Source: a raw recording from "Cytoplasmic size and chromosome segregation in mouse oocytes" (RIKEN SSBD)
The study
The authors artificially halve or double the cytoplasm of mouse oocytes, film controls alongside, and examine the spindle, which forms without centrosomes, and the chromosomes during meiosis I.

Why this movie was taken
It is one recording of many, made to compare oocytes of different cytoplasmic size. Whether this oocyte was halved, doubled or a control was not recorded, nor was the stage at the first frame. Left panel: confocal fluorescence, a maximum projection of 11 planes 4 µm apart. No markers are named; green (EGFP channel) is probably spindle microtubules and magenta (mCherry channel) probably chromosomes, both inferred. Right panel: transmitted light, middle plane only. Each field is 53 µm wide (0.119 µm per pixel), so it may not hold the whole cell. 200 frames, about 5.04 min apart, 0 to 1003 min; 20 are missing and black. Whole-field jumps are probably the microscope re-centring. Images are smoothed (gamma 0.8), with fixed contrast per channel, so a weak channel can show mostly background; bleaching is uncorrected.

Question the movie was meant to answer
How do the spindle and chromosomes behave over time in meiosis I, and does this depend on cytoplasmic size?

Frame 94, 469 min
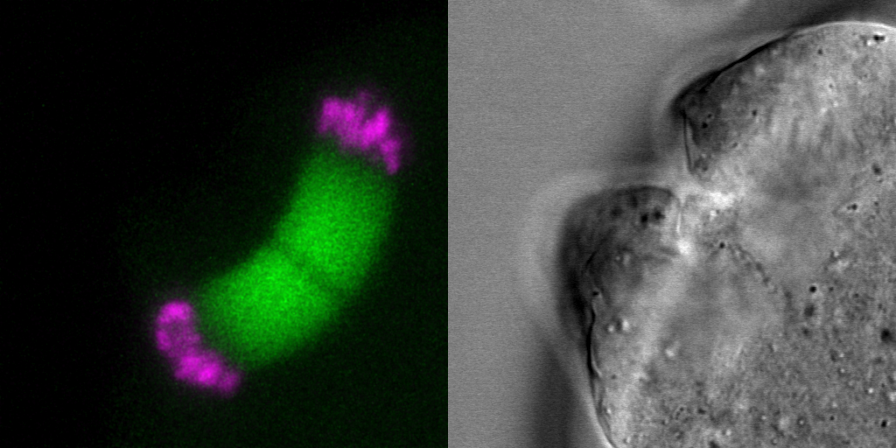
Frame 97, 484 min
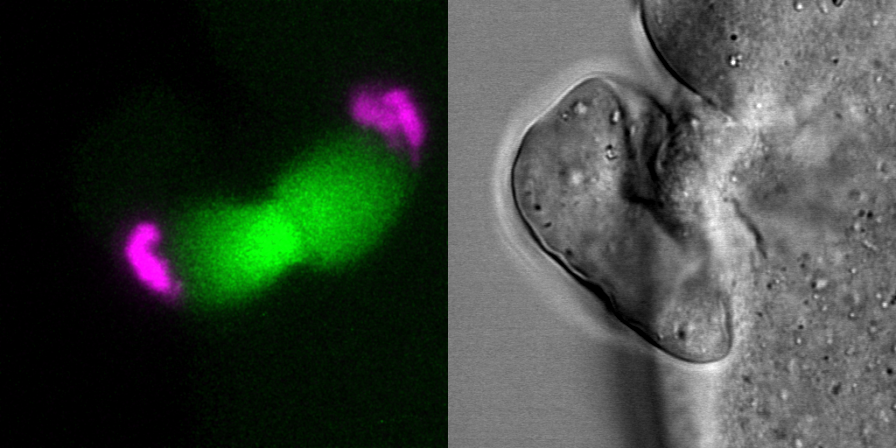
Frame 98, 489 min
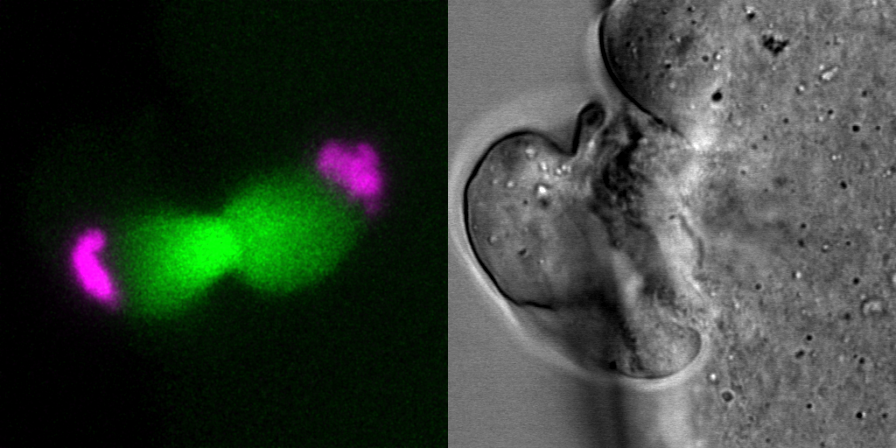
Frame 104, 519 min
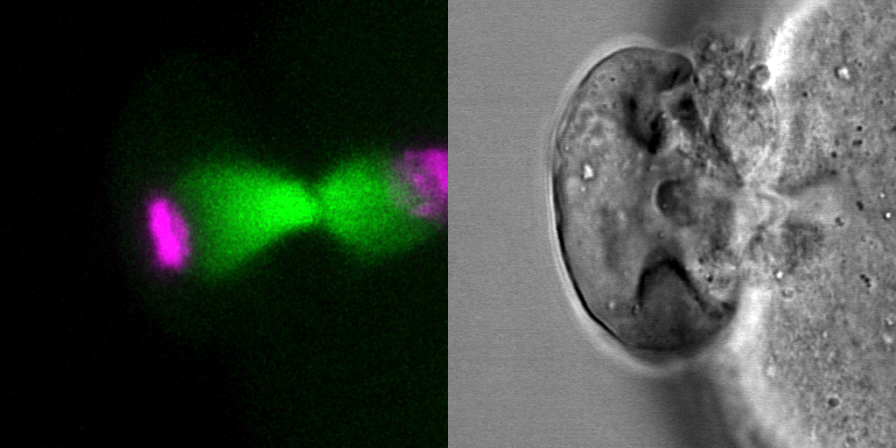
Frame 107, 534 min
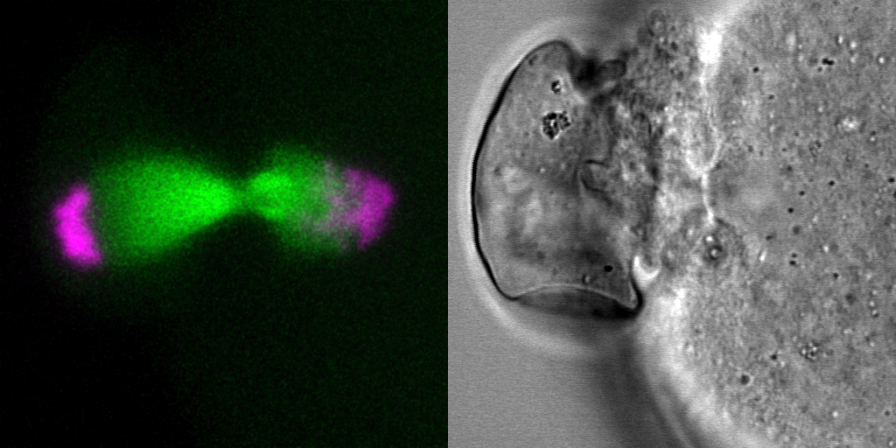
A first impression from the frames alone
A spindle lying along the cortex raises two bulges in anaphase I, and only one becomes the polar body. Frames: at 454 min two cortical bulges stand near the two chromosome sets. By 484-489 min the one over the outer set is a large lobe while the other remains on the oocyte side and then relaxes. The final polar body is still small. Inference: both chromatin sets can induce protrusion, and a later symmetry-breaking step picks one. This resembles what is described for anaphase II, whereas most meiosis I spindles lie perpendicular to the cortex. The spindle axis swings as the lobe grows, but whether the swing causes or follows the choice is open.

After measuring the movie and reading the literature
Two bulges rise; one becomes the polar body
In one mouse egg cell's first meiotic division the spindle lay flat under the surface, a bulge stood beside each separating chromosome set, and within about half an hour the spindle swung and only one bulge became the polar body, a pattern already known from the second division.

Tests this claim needs but cannot get here come first: there is no F-actin label, no z-resolved distance, and no size class, so what raises the bulges and what chooses between them remain untested. The count is one clear case among three oocytes seen in anaphase I, with one more possible.

A mouse oocyte normally sends its first spindle to the cortex end-on and pinches off a small polar body around the outer pole. In this oocyte the spindle lay flat. At early anaphase (frame 90) its axis was 47° and the cortex beside it about 45°, with the midzone 10.6 µm from the surface. Five minutes later two lobes stood on the surface, one beside each chromosome set, with a notch over the midzone. The notch deepened on that side only. The lower-left lobe took in its chromosomes from about frame 96 and became the polar body. The upper-right lobe was still present at 98 and gone or indistinct at 99-100, but the field's top edge and a focus change make that step the least certain.

Could the projection have made this? The lobes are seen in single-plane transmitted light, not the projection. A hidden end-on tilt fails, because projected separation had reached 33-34 µm by frames 94-95, as long as later when the spindle crossed the cortex. Pairing lobes with chromosomes does combine a projection with a single plane, so distances are approximate.

The axis stayed at 50-52° through frame 94, then swung to 21° by 98 and 5° by 107. At 94 the later extruded set was nearer the outline (5.9 against 10.9 µm), so unequal position was visible before the swing. Against an earlier bias, the sets were equal within error at 90 and one measure was reversed at 93.

L22 may repeat the event, with lobes by both sets and a fast turn, but a missing frame hides the collapse, and by eye its extruded set was not clearly the nearer one. L31, end-on in projection, showed one bulge; L24 was uninformative.

The pattern matches anaphase II, where two protrusions form, one furrow destabilises them, and one collapses. For meiosis I, non-perpendicular spindles with early one-sided furrows and asymmetric division are published; that paper describes paired protrusions for meiosis II in the passages read, and its movies were not viewable. What is left as new is one meiosis I example. The main rival, cortex displaced beside a furrow, stays open. The source paper was not found beyond its abstract, which does not mention this.

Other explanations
1. The second lobe is only cortex displaced beside the furrow, not a chromatin-induced protrusion (about 25%). FOR: one-sided furrowing alone makes neighbouring cortex look bulged in Nampt-depleted oocytes; at 95-97 the upper-right lobe is broad and smooth and its chromosomes are 7-10 µm from its edge. AGAINST: at 91 both lobes look alike while the notch is still shallow. Not excluded without F-actin.

2. The spindle was pole-on out of plane (under 5%). AGAINST: projected separation is already full length at 94-95.

3. Artefact of focus or re-centring. For the two lobes and furrow, under 3%: they are seen over successive frames 91-98, though frame 92 is defocused. For the timing and speed of the losing lobe's flattening it is a real possibility, since edge cropping and focus change coincide.

4. The whole oocyte rolled. Partly possible, as local cortex orientation also changes. AGAINST as the full account: the final axis crosses the cortex and one set is outside.

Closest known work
NEAREST FOR MEIOSIS I: PMC6168559 (opened). SAME: untreated mouse MI oocytes; non-perpendicular spindles furrow early and on one side; if one pole anchors to the cortex, the spindle migrates and protrudes and division is asymmetric (n=13, Fig. 8f); it cites earlier claims of a parallel MI spindle rotating 90°. DIFFERS: it describes two empty protrusions for MII; the passages read do not report a second, losing MI protrusion. Its Fig. 8f and movies were not viewable and may show one.

NEAREST FOR MECHANISM: PMC8448345 (opened). SAME: two protrusions over two DNA clusters, furrow between them, rotation, collapse of the loser, extruded cluster usually nearer the cortex. DIFFERS: meiosis II after activation. Credits Maro and colleagues with the first description.

PMC3179692 (opened). SAME: one-sided midzone furrow plus cap protrusion rotates the spindle. DIFFERS: meiosis II.

PMC3690527 (opened). SAME: Cdc42-GTP in two protrusions in anaphase II. DIFFERS: one cap over the segregated homologs in anaphase I.

PMC7341875 (opened). SAME: one-sided furrow and bulges in MI. DIFFERS: Nampt depletion, long slow spindles, enlarged polar bodies.

LEFT AS NEW: only the paired lobes, one of them losing, in one MI oocyte.

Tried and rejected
Pole-on out-of-plane spindle: rejected by unforeshortened separation. Focus or stage artefact as the source of both lobes: rejected by persistence. 'The nearer set wins from the start': not accepted; pre-94 distances are equal within error or reversed at 93, and L22 may point the other way by eye. KMeans separation in metaphase and in pole-on L31 frames is not a real distance and not used as one. Size class of this oocyte: not attempted, as the cell exceeds the field.

